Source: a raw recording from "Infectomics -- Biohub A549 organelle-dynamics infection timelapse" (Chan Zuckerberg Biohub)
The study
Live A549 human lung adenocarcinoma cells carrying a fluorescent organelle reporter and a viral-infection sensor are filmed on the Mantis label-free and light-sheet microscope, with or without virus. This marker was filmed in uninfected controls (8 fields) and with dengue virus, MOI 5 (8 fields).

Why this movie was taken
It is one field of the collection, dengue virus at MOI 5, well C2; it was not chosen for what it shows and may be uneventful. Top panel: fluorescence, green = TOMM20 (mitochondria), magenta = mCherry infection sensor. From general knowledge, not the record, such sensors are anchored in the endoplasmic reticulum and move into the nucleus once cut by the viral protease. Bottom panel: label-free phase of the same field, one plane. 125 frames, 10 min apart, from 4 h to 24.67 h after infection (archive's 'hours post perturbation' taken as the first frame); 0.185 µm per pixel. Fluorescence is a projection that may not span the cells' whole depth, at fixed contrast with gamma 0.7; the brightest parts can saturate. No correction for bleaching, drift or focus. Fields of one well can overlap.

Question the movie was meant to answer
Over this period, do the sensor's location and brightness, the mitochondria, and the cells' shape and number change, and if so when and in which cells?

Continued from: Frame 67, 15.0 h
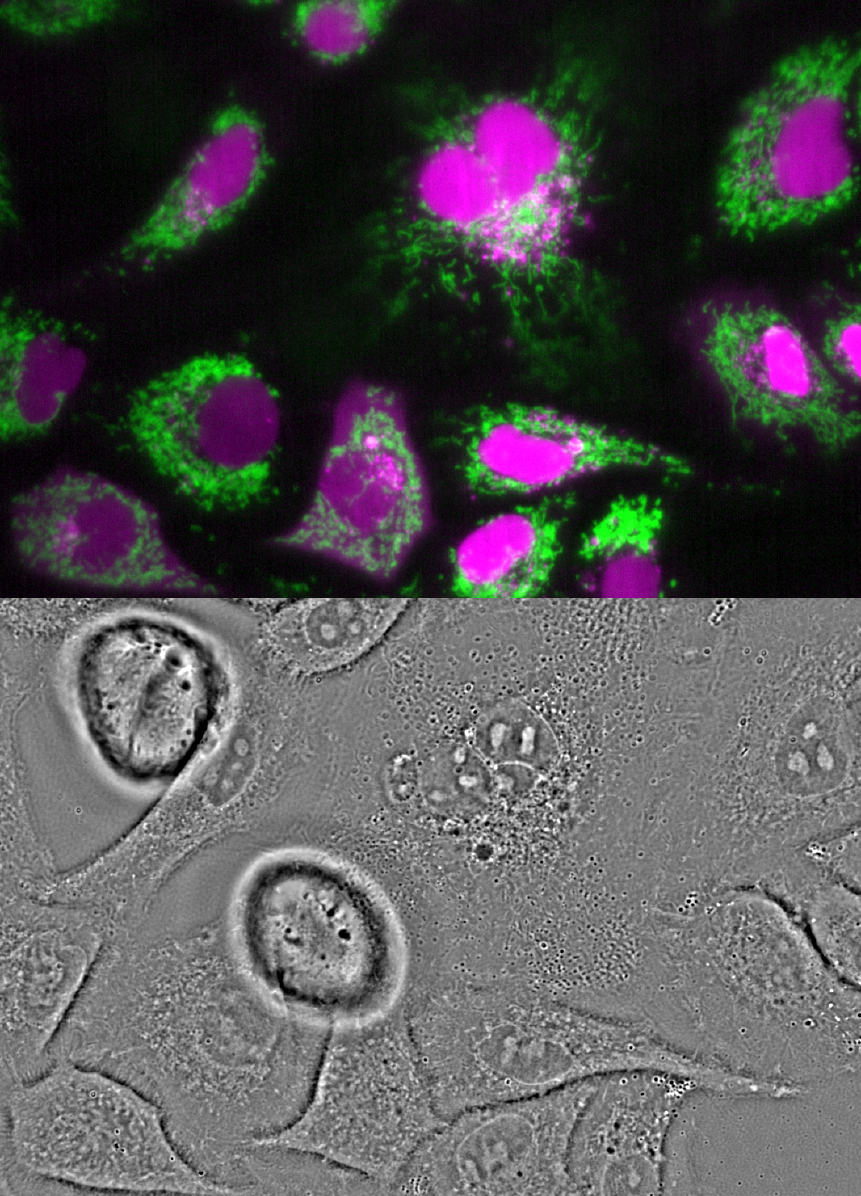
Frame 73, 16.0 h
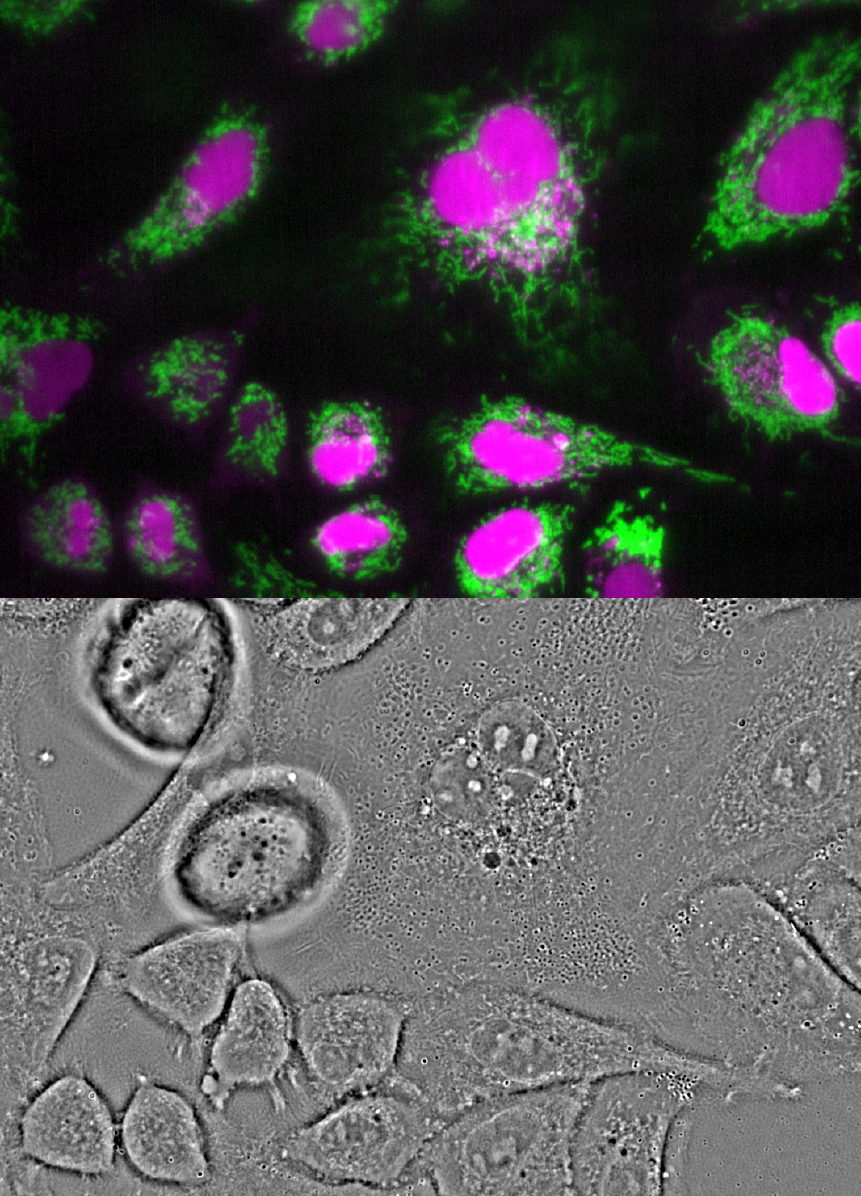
Three neighbouring cells have completed mitosis within about half an hour, so the leakage-in-dying-cells alternative from the last note can be dropped. The cell beneath the central rounded one is round by 15.3 h and pinched into two blebbing daughters by 15.5 h; the bottom-left cell follows at 15.8 h. Their brief surface blebs subside as the daughters respread, consistent with cortical contractility during cytokinesis rather than apoptosis.

The crescent-mitochondria cell, long the dim one, also divides. Its nuclear mCherry fades and its crescent loosens at 15.3 h, short mitochondria scatter through the round cell by 15.5 h, and two daughters separate by 16.0 h.

The first pair regains concentrated nuclear sensor by 15.7 h and the bottom-left pair by 16.0 h, whereas the crescent cell's daughters have not clearly done so. This again fits re-import of already soluble mCherry, not new dengue protease cleavage. The close timing may be chance. Both old rounded cells remain undivided. Most non-dividing cells keep threadlike networks, but the lower-edge cell's mitochondria stay packed in a dense clump beside its nucleus.

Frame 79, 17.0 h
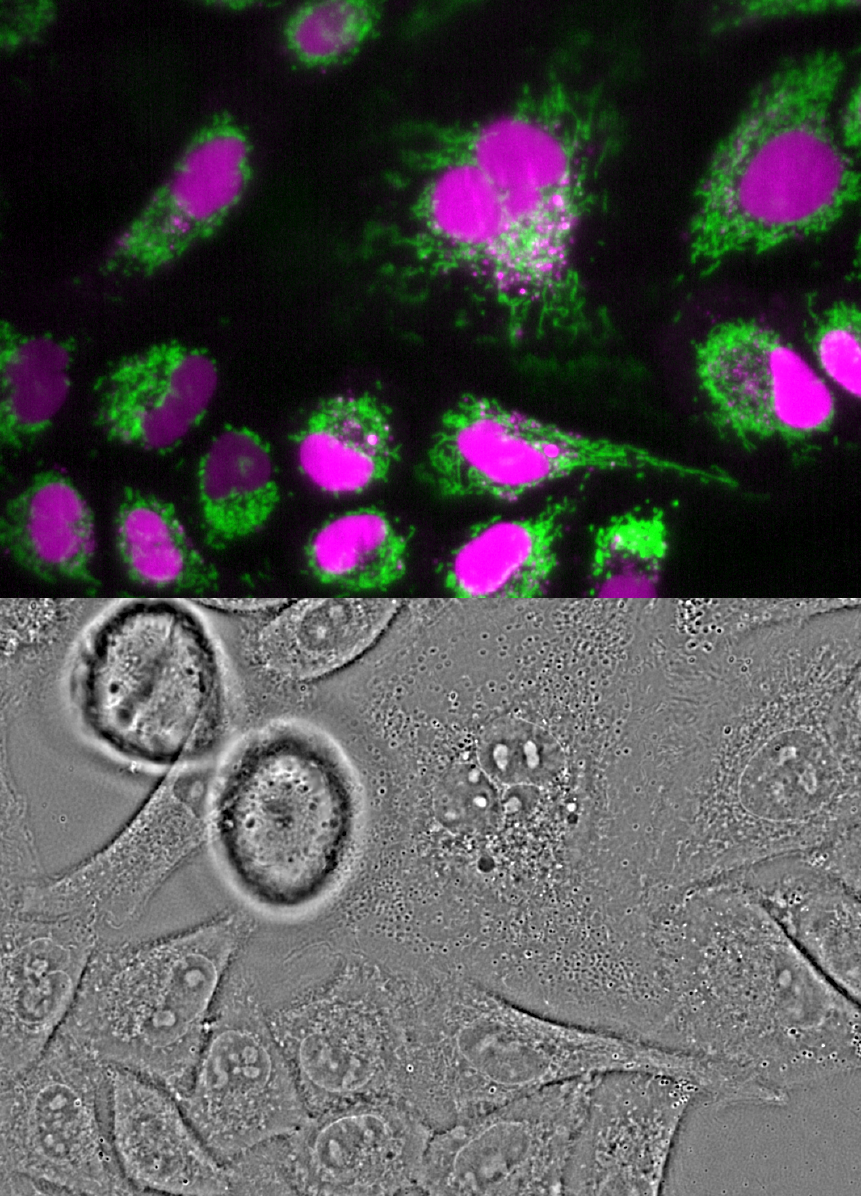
The crescent cell's daughters now complete the nuclear recovery that was uncertain at 16.0 h. Their diffuse mCherry concentrates in both nuclei by 16.2 to 16.3 h, and nucleoli are clear by 17.0 h. Both nuclei settle near the parent's dim level, while the neighbouring pairs remain brighter. Dim does not mean unreleased, however: each nucleus holds about five to six times the mCherry of its cytoplasm, whereas uninfected nuclei stay below theirs. The low level is therefore probably low reporter expression inherited through division, with the sensor nonetheless relocated. The balance between nucleus and cytoplasm is a better guide to protease activity here than brightness.

All the new daughters respread fastest between 16.0 and 16.5 h, closing gaps with their neighbours. In the crescent daughters, short mitochondria regrow and gather on one side of each nucleus, probably around the microtubule-organising centre.

The large cell's mitochondrial threads extend leftward while its granules stay clustered. The lower-edge cell still holds its dense TOMM20 clump, possibly crowding or stress. Both old rounded cells remain undivided, the central one having drifted upward early on.

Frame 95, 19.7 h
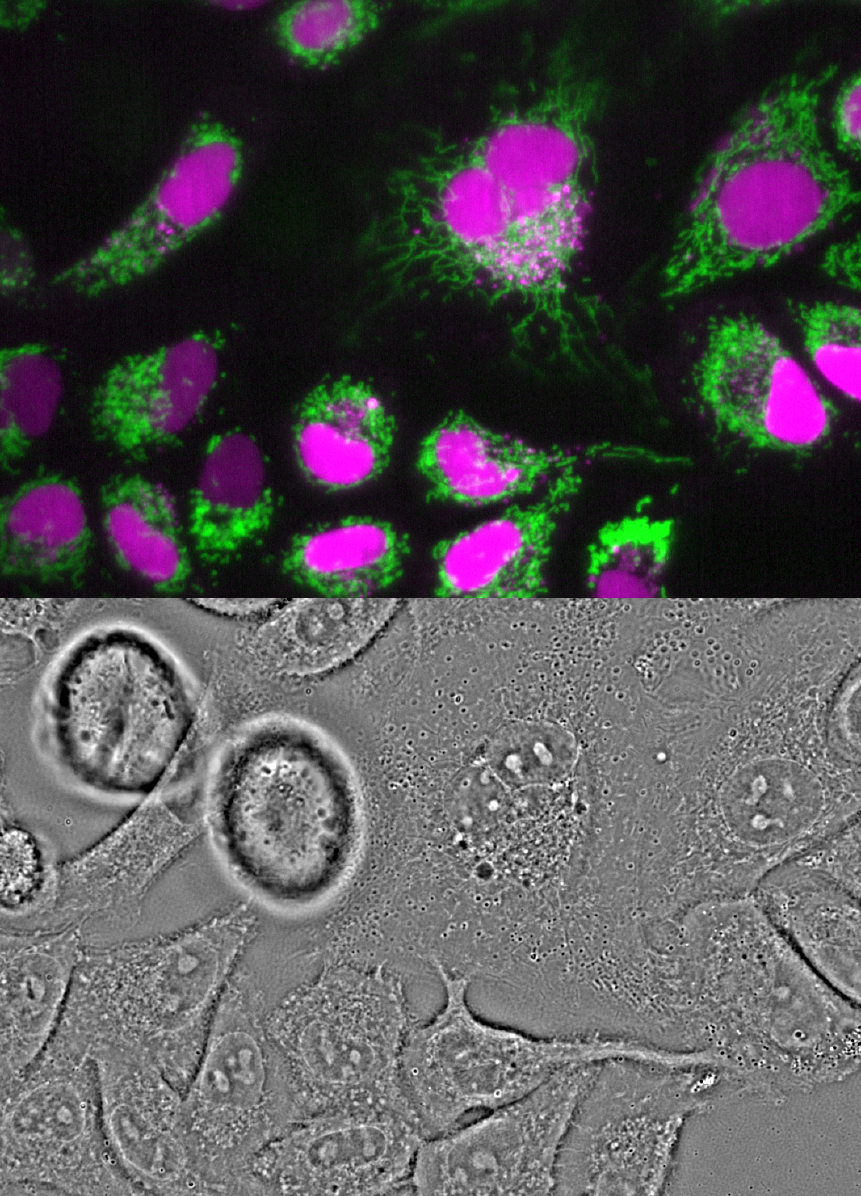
The culture enters a quieter phase with no new divisions, and the sensor's distribution has reached a plateau. Nearly every intact nucleus in view now holds several times the mCherry of its cytoplasm, including the dim crescent daughters, and none changes abruptly. Uninfected nuclei remain darker than their cytoplasm at this time, so by nearly 20 h most cells here have probably been exposed to dengue protease.

The long-tailed daughter of the bottom-centre cell changes most. Mitochondria in its tail become sparse and separated from the main network by 18.8 h, although the tail persists. By 19.7 h its body has contracted between concave edges and a thin new attachment, probably through actomyosin tension. Its nucleus is indented and its mCherry mottled, but still nuclear, so mitotic envelope breakdown is not evident; early stress is possible.

The large multinucleate cell regrows fine mitochondrial threads downward and leftward. The lower-edge cell keeps its TOMM20 clump, making a brief rearrangement less likely. A small, granular rounded cell appears at the left edge by 17.5 h, possibly dying, but its rounding was not seen. Both old rounded cells remain undivided.

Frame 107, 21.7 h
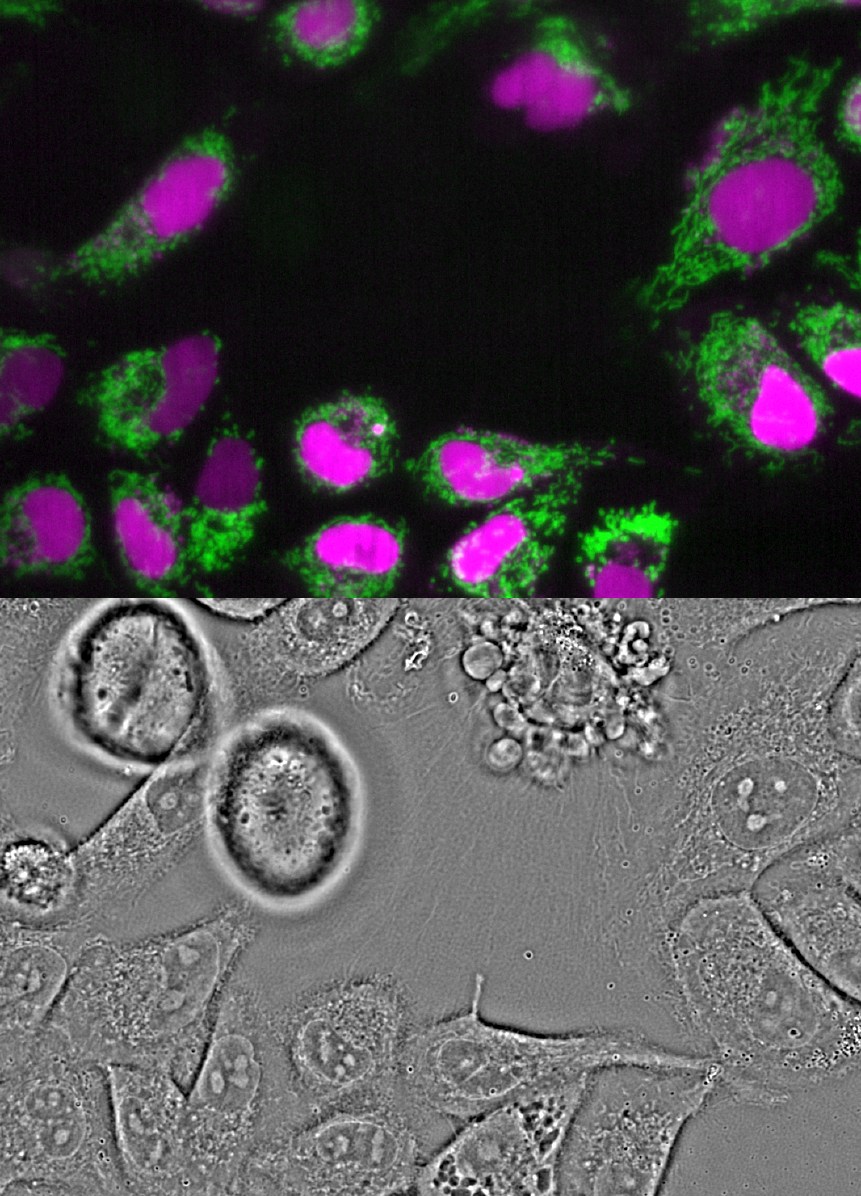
The large multinucleate cell collapses abruptly, probably dying by an apoptosis-like process. It is still broadly spread at 21.5 h, with threadlike mitochondria and no preceding fragmentation or sensor jump, although its nuclei have been full of sensor for hours. Ten minutes later, by 21.7 h, its wide sheet has torn free, leaving faint retraction traces, and its body has contracted upward into a mass of large blebs. Cortical actomyosin contraction pushing membrane out would produce these. Its mCherry stays in a smaller, lobed nuclear cluster with TOMM20 bunched to one side, which argues against mitotic envelope breakdown. Infection may contribute: another dengue field of this well lost a cell in the same way by about 19 h, and no such collapse was seen in three uninfected fields. An already abnormal multinucleate cell could also fail spontaneously.

The bottom cell under the long-tailed daughter fills with small dark vesicles or vacuoles from about 20.3 h, and they grow and persist. They may be swollen ER, endosomes or macropinosomes; its nucleus keeps its sensor, and its mitochondria become shorter and more beaded.

The long-tailed daughter elongates again and its nuclear mCherry evens out, weakening my stress suggestion. Other nuclei hold their sensor levels, and both old rounded cells remain undivided.

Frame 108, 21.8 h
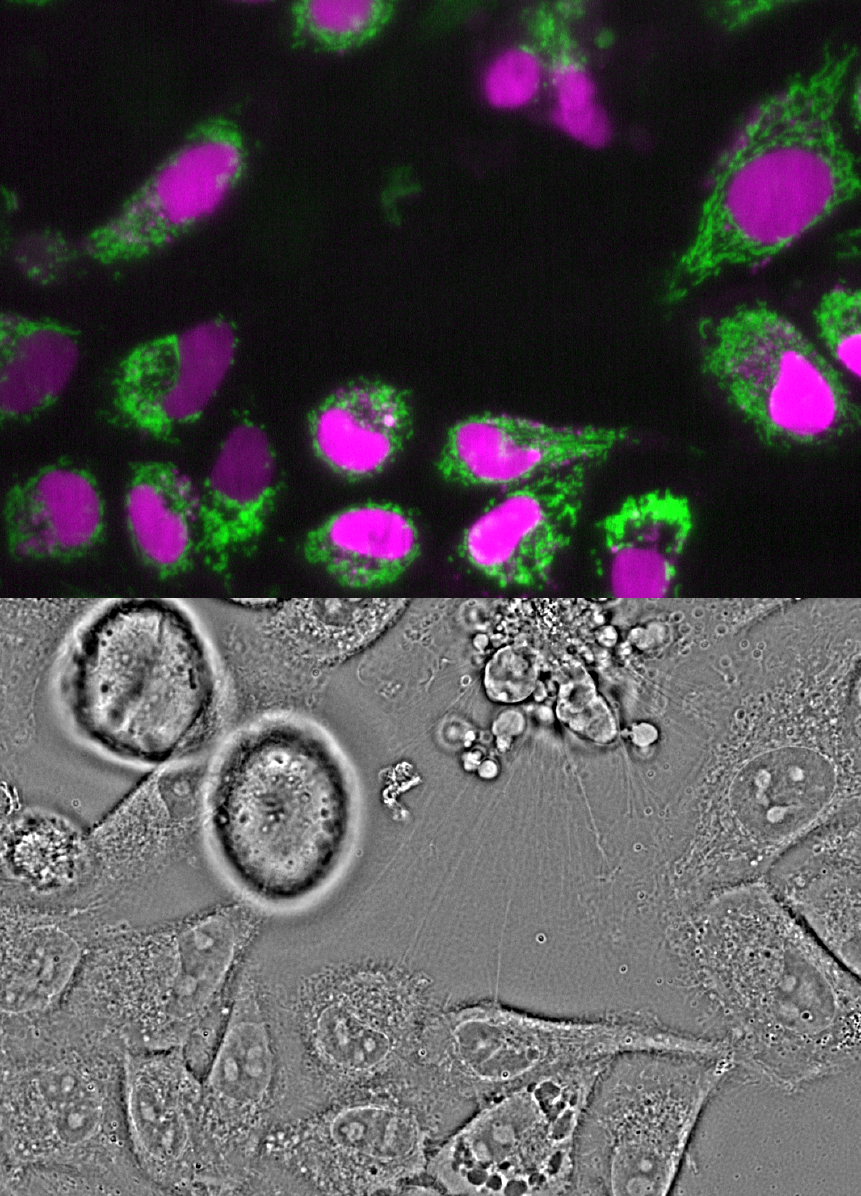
The large multinucleate cell is now breaking apart, which strengthens the apoptosis-like reading. Its single sensor-filled cluster has separated within ten minutes into two bodies, each matching a large rounded protrusion in phase, with smaller blebs around them. These could be separate nuclei or nuclear fragments being pushed into apoptotic bodies by continuing cortical contraction, or large blebs filled with mCherry that has leaked from the nuclei. Because the mCherry remains concentrated, the membrane around these bodies is probably not yet open. TOMM20 persists between and above them, dimmer and less organised. Thin retraction fibres fan out beneath, marking where the sheet was anchored.

Surrounding cells show no matching response: their nuclear sensor is steady, at several times the cytoplasmic level, so carrying relocated sensor does not by itself mean imminent death. The vacuolated lower cell now holds larger, more distinct vacuoles around its margins, probably by swelling or fusion. Its nucleus keeps its mCherry, but its mitochondria are short and fragmented, squeezed between the vacuoles. The long-tailed daughter's upward spike thins to a faint strand.

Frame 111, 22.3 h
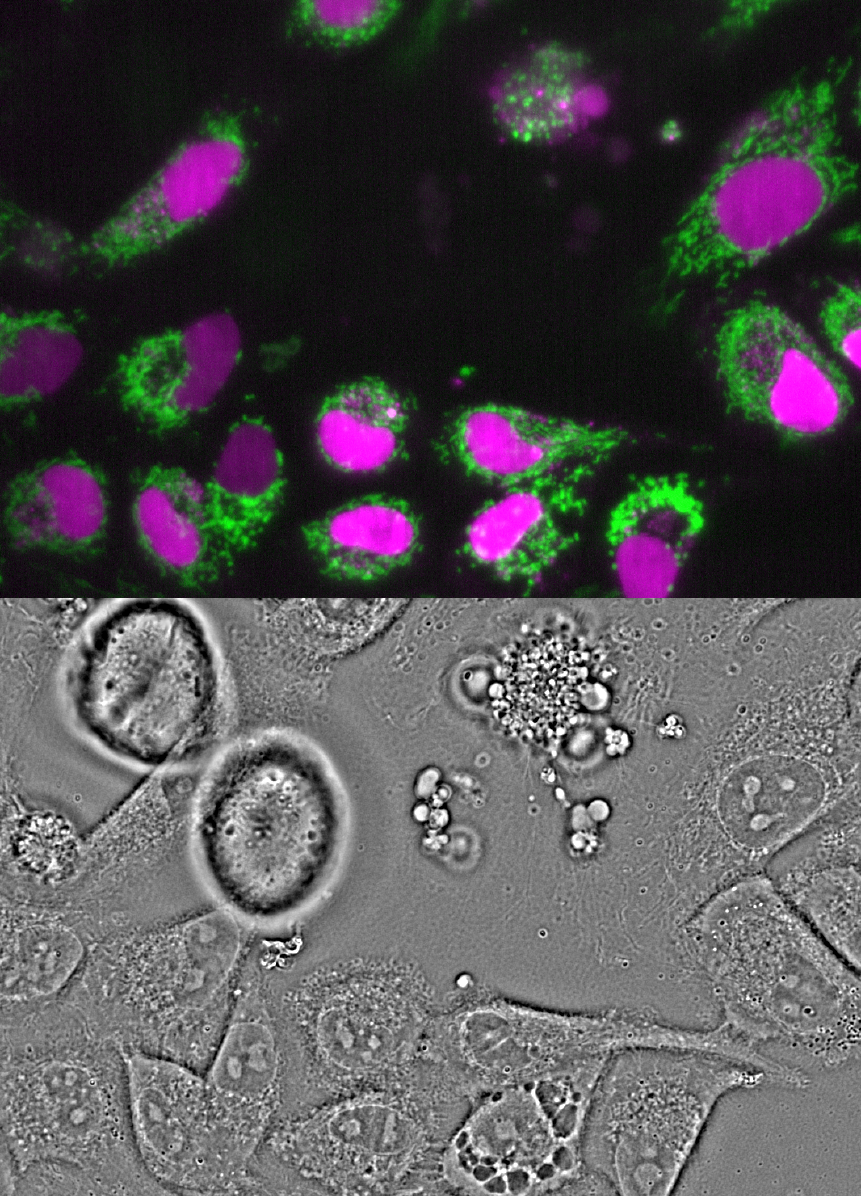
The large multinucleate cell is finishing its breakup into apoptotic bodies. By 22.0 h it has balled up into a tightly granular mass ringed by blebs, and bleb clusters then separate from it, one still trailing beads of membrane at 22.3 h. Its TOMM20 now forms scattered dots, so its mitochondria fragmented after the cell collapsed, not before.

Its mCherry-filled bodies become smooth spheres by 22.2 h. By 22.3 h the left sphere has nearly vanished from the sensor image, but in phase it has become a blurred, haloed ring, so it has probably risen out of the imaged depth rather than emptied. Membrane opening, as in secondary necrosis, is possible but not shown. The smooth spheres favour mCherry-filled blebs over intact nuclei.

The vacuolated lower cell's vacuoles enlarge to several micrometres and press together around its nucleus, which keeps its sensor, while its mitochondria stay fragmented; it is strained but intact. The long-tailed daughter's tail lengthens past the lower-edge cell's corner. Surviving nuclei keep their relocated sensor without any abrupt change.

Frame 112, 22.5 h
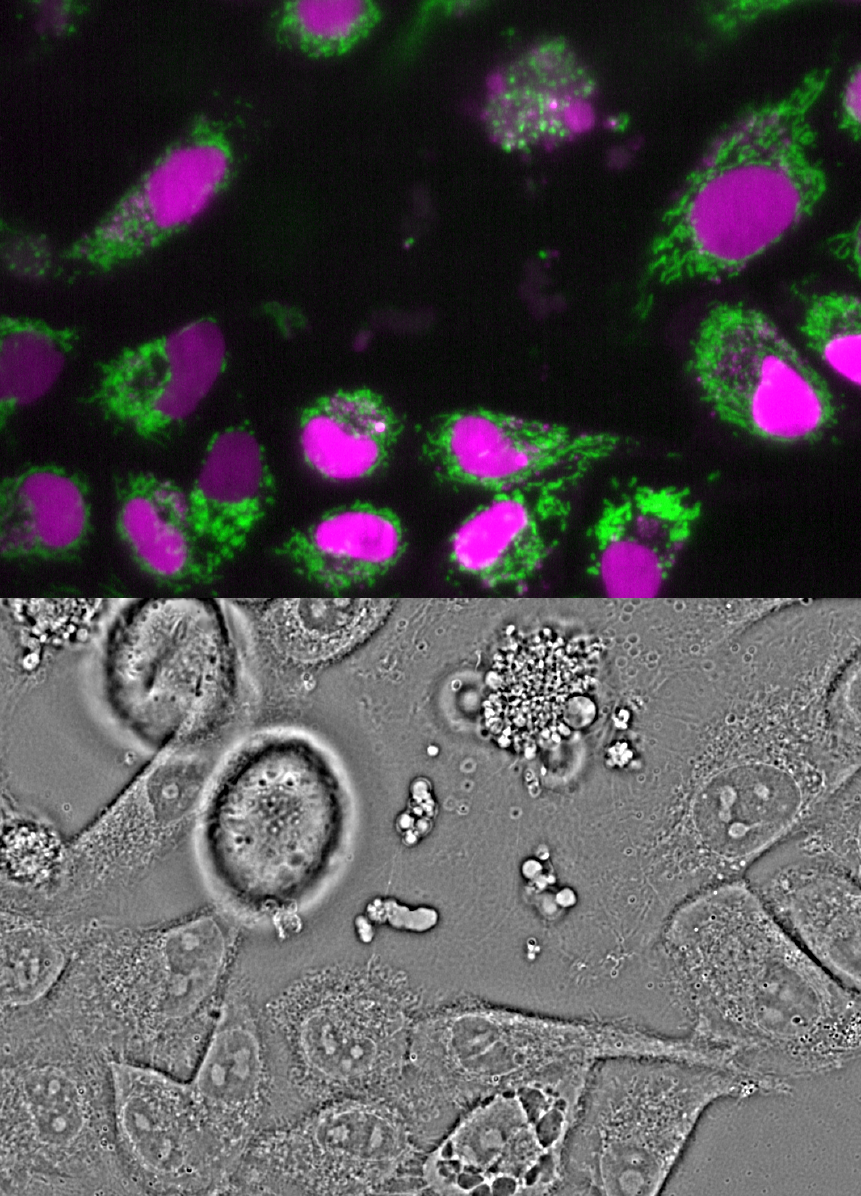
The large multinucleate cell's breakup is now mostly dispersal. Its detached bleb clusters have shifted and separated across the bare area, some carrying faint mCherry and a speck of TOMM20, so cytoplasm and bits of mitochondria are packaged into the fragments. The central granular mass still holds scattered TOMM20 dots, and its right sphere still contains mCherry. The left sphere remains blurred in phase and nearly dark, which fits a bleb lying above the imaged depth.

The lower-edge cell loosens its TOMM20 clump: the continuous arc over its nucleus splits into two dense patches, with short pieces pushed outward. This suggests crowded mitochondria that can still move rather than a fixed aggregate, although focus may contribute. Its nucleus keeps its sensor.

The vacuolated cell remains packed with vacuoles around an intact nucleus. A second granular, blebbed cell shows more fully at the upper-left edge, probably dying, but its collapse was not seen. Neighbouring nuclei hold their previous, largely nuclear sensor distribution.

